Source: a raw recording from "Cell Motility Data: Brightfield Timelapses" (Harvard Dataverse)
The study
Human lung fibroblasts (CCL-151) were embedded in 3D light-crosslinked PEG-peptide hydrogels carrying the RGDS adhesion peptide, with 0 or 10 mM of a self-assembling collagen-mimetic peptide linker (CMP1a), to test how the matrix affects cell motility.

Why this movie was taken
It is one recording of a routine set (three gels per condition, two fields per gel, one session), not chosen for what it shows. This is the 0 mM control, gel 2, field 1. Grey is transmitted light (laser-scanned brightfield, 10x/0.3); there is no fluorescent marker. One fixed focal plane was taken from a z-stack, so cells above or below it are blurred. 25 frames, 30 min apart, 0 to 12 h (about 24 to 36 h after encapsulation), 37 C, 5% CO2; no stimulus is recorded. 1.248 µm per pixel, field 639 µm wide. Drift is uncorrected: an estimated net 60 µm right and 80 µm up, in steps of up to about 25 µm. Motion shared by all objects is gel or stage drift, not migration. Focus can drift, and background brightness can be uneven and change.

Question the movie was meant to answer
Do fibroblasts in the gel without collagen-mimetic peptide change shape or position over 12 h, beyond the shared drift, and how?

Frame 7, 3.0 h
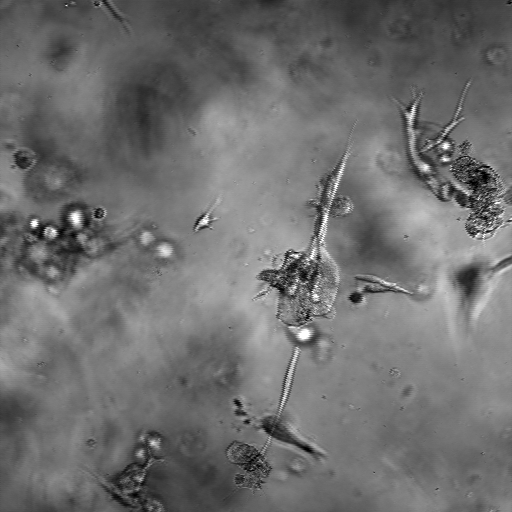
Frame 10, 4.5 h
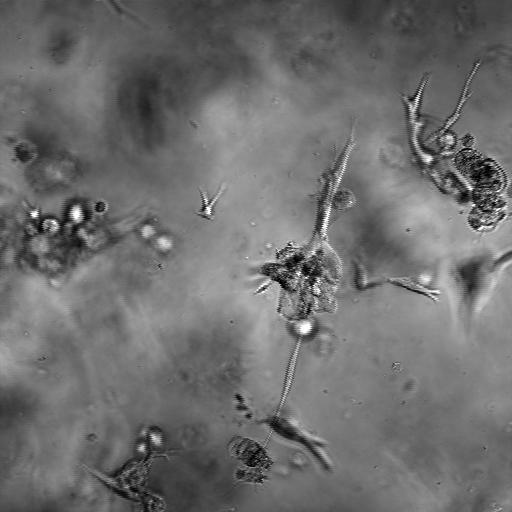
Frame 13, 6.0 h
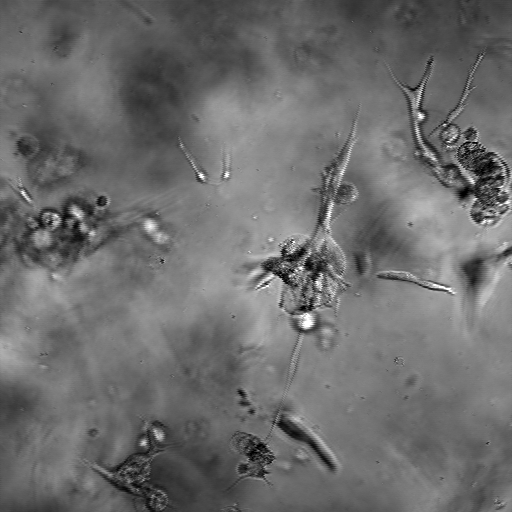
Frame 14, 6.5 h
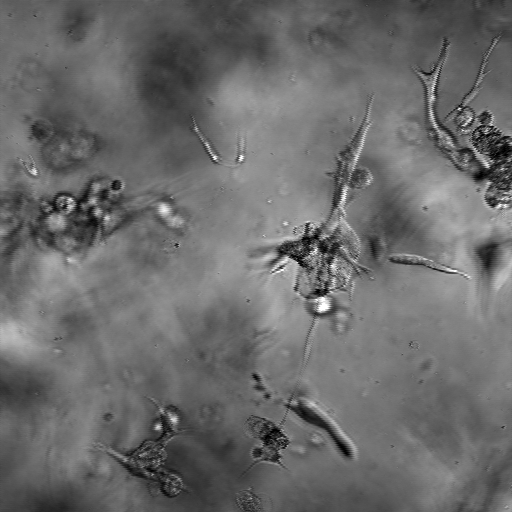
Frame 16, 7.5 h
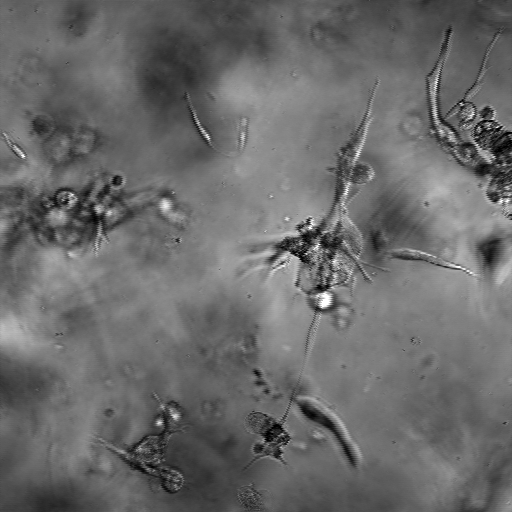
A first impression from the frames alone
One small motile body becomes two motile bodies: late cytokinesis or self-fragmentation. Seen: the traveller stops and becomes compact and spiky (about 2.0-3.5 h), then opens into a V. By 5.5-6.0 h it is two elongated bodies with adjacent bases and a faint bridge. The bridge disappears at 8.0 h, the near ends shorten away from the gap, a speck stays behind, and both bodies later move separately. My notes considered a torn cell, two cells or a forked cell, but not division. Established: dividing animal cells usually halt and round up, and daughters can stay joined by a bridge that is cut later and can leave a midbody remnant. The sequence is loosely compatible with that. Against it, no large smooth mitotic sphere was seen, the body is very small, and the split ran through a V. Inference: either an unusual small-cell division or a cell pulling itself into two motile pieces, at least one possibly without a nucleus.

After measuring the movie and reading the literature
A crawling body splits in two
In a synthetic gel, one small crawling body (a single case) forks into a V, stretches a thin thread between its two arms for about two hours and ends as two separate pieces; tearing itself apart seems somewhat likelier than cell division, but no nuclear marker was present to decide.

What is missing comes first. This is one event, in one focal plane, at 30 min sampling, without a nuclear marker. My two attempts to detect the thread automatically failed, so the thread and its loss rest on visual inspection, and the distances are hand-marked.

The observation itself is real. A small body leaves the left cluster, travels about 75 µm in 2 h (by eye) and halts, its centroid moving only a few micrometres between 2.0 and 3.5 h. It is compact but never a smooth ball, and a north-east arm persists. By 4.0 h a second arm has grown; at 5.0 h the body is a V with touching bases. From 5.5 to 7.5 h two bodies are joined by a thin curved thread. The near-end gap widens from 5 to 37 µm and the thread lengthens from about 25 to 46 µm. At 8.0 h the thread is not seen; the left body shortens from 68 to 48 µm, while the right end hardly moves. Summed area matches before and after in frames 9-13 and 17, but was smaller at frames 5-8 and is inflated at 14-16. Overlap of two bodies at different depths could imitate one body early on. A field jump coincides with the loss of the thread, though focus did not change.

I favour fragmentation at about 50%, with cytokinesis at 32%. The pieces continue arms that were already protruding when a dividing cell should have been near metaphase. Mesenchymal cells in 3D can divide while elongated, but two measured lines almost always withdraw protrusions first (PMC4872764). The speck lies near the left body's rear, not at mid-thread. Another traveller in this movie forks three times without a seen split, although the third fork met the field edge. Forked bodies in two other gels stay whole. In all, 1 of 6 closely inspected bodies split, and 0 of 5 other movies showed a clear case. Against fragmentation, the halt, near-equal pieces and long-lived bridge also fit division.

Rupture into motile pieces is already described in dendritic cells with disturbed microtubules or lacking Lfc (PMC7265309), and cytofission in Dictyostelium (PMC2645504). What is left as new is at most one candidate in an untreated, presumed fibroblast in a synthetic gel; cause and nuclear content are untested. The source paper could not be opened.

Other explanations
1) Late cytokinesis, about 32%. For: halt and compaction of about 1.5 h, near-equal pieces, thin bridge then lost; fibroblasts in 3D can divide without rounding (PMC4872764, opened). Against: no smooth round stage, an arm persists throughout, new arms at frames 8-10; over 95% of dividing HT1080 and over 99% of MDA-MB-231 cells in 3D collagen withdraw protrusions first (same paper; not shown for lung fibroblasts or PEG gels); speck not at mid-bridge. Needed test: nuclear label, frames every few minutes; not possible here.
2) Two small cells overlapping or travelling as one, then parting, about 13%. For: one focal plane; bodies elsewhere in the field touch and part (frames 6-11). Against: one compact body for at least 1.5 h; continuous thread. Needed test: z-stack; not available.
3) One cell still linked out of focus, about 5%. For: no working detector proves the thread absent. Against: abrupt shortening, separate later positions, unchanged sharpness.
4) Drift, splice or focus artefact: very unlikely. The thread is seen in five frames, three of them after the first field jump.

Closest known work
PMC7265309 (Kopf 2020; opened): nearest. Same: cells in complex surroundings keep competing protrusions, fail to retract and rupture into motile pieces (migratory cytoplasts). Differs: dendritic cells under nocodazole or lacking Lfc. What is left as new: at most one candidate case in an untreated, presumed fibroblast body in a PEG gel, cause untested.
PMC2645504 (Nishimura 2009; opened): cytofission model; its introduction describes multiple leading edges tearing a cell into fragments outside the cell cycle. Differs: Dictyostelium, theory.
PMC4872764 (opened): elongated mitosis in 3D collagen, including MEF and CAF; supports the division rival. Differs: protrusions are normally withdrawn first in the two lines measured.
PMC12341899 (not opened; search extract): enucleated cells still locomote; other organisms.
PMC3857815 (not opened; search extract): dermal fibroblasts in degradable PEG gels with multipolar shapes; the extract mentions no splitting.

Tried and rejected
Thread cross-profile with random-path null: failed its positive control at frames 15-16, so its null at frame 17 was not used. Hessian ridge-path test: crashed, no result, not rerun for lack of calls. Area as a mass measure: not usable at frames 14-16; it also rises from frames 5-8 to 9-11, so it cannot prove conservation. Possible second split right of the central mass (frames 6-11): not counted, as several separate bodies touch and part there. Speck as midbody: not supported by position, origin untested. Later tracks of both pieces: followed by eye only; the printed measurements were cut off after frame 21.

